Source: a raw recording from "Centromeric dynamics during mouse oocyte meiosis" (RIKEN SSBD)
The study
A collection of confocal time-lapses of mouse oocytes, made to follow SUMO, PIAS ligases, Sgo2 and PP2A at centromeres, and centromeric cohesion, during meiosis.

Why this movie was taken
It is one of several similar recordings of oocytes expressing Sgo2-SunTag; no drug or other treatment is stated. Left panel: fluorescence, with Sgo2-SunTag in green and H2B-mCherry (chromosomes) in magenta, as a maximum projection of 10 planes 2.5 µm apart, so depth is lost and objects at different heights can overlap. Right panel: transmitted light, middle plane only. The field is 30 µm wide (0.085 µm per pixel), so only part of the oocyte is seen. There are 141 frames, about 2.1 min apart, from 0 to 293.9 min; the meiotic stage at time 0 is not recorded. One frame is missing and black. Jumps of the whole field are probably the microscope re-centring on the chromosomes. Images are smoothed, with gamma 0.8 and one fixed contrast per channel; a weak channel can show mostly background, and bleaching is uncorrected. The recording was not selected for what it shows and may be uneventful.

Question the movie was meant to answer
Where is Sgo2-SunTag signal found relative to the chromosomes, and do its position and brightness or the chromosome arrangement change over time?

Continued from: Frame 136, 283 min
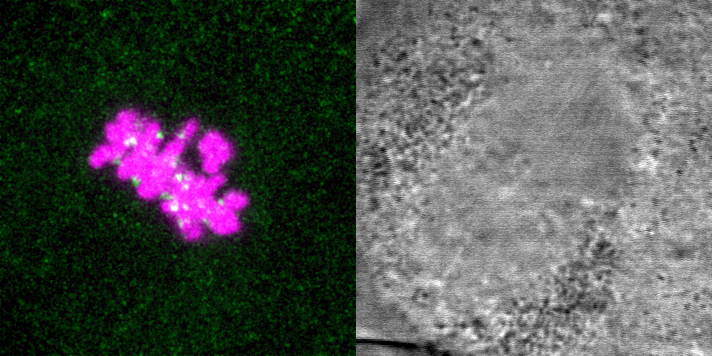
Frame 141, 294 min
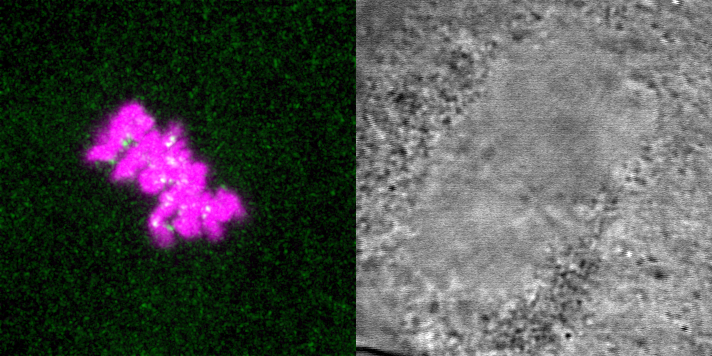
The oocyte brings its dyads into a near-complete metaphase II plate as the last ones are drawn in. The cluster that looked almost detached reaches its neighbours by 286–288 min and lies within the band by 292 min, while the slender rod beside it aligns across the band and then shortens into it. The band narrows from about 9 to 7 µm but stays about 13 µm long.

At 290–292 min it resolves into parallel columns along the presumed spindle axis. Sgo2-SunTag foci lie through the band, only slightly closer to its midline than the chromatin as a whole, with chromatin extending both ways. Sister centromeres gathering at the equator with arms splayed outward could produce this, but the bias is too small here to establish it, and dyads lying end to end could look similar. The columns blur by 294 min, probably from a small rotation, and the margins remain uneven.

Sgo2 persists and sisters have not visibly separated, so the recording ends before any anaphase II. It is compatible with metaphase II arrest, but too short to demonstrate it.

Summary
Meiosis removes cohesion in two steps: arm cohesion goes at anaphase I, while centromeric cohesion, protected by Sgo2–PP2A in other work, holds sisters together until anaphase II. From 0 to 73 min this oocyte held joined bivalents in a band of nearly constant size that rocked without net turning, several with Sgo2-SunTag at opposite tips, as expected when homologous centromeres face opposite poles. Anaphase I began between 73 and 76 min. Homologues formed two sets by 80 min, while Sgo2 foci faded almost completely. Within about 5 min of anaphase onset the cortex folded in beside one set, probably as the other set was pushed into a polar body. The retained set stayed condensed and clustered into a compact mass by about 103–128 min. It loosened from 141–147 min without nucleus-like swelling, and Sgo2 foci reappeared, clear by 153 min. Dyads then formed a prometaphase II belt with Sgo2-marked ends inward, an arrangement probably made by spindle microtubules. Some opened into V shapes joined at Sgo2. The belt closed, stray dyads joined, and a near-complete metaphase II plate formed by 290–294 min. Sisters did not visibly separate.

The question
The movie answers partly. Sgo2-SunTag lies mainly at bivalent tips in meiosis I (0, 63 min) and at inward-facing dyad ends in prometaphase II (178, 206–214 min). In the final plate foci lie through the band, without a firm bias to its midline. These positions fit centromeres, but no centromere marker is shown and projection can misplace foci. Brightness clearly changes with stage: foci are bright until 76 min, mostly dim at 78 min, nearly gone by 80 min, absent above background from about 82 to 145 min, and back by 147–153 min. Diffuse Sgo2-SunTag does not fall over this gap, and the foci return, so bleaching is not the cause. Three sibling oocytes also lose their foci around anaphase I; in two, foci return roughly an hour or more later. Chromosome arrangement changes clearly throughout. Residual anaphase Sgo2, exact amounts and most sister-centromere positions remain unresolved, as do PP2A and cohesion themselves.

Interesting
1. Sgo2 foci are undetectable for about an hour, although sisters later appear still joined. Most endogenous Sgo2 is reported to leave pericentromeric chromatin at exit from meiosis I and to be recruited again toward metaphase II (PMC12436617), so the tagged protein behaves as expected. Centromeric Rec8 may need little Sgo2 once separase activity falls. The drop is certain; complete absence is not. Quantify Sgo2 against a centromere marker in full stacks, alongside endogenous Sgo2, Rec8 and a separase sensor.

2. In prometaphase II, Sgo2-marked ends face inward and arms splay outward, including V-shaped dyads at 187–189 min; at 202–214 min the foci lie consistently nearer the hollow than most of the surrounding chromatin. Kinetochores may be held at the spindle surface while chromokinesins or steric exclusion push arms out. I am fairly sure of the geometry, not the cause. Image labelled microtubules and kinetochores in 3D, then inhibit Kid.

3. Signal over the chromosomes away from the foci is higher than in the surrounding cytoplasm before anaphase I, lower after it, and higher again in meiosis II, and two siblings show the same cycle. A weak chromosome-wide Sgo2 pool may come and go with the centromeric one, but blur from foci in a projection could mimic this; confidence is low. Measure arm signal in single planes and compare with an untagged control.

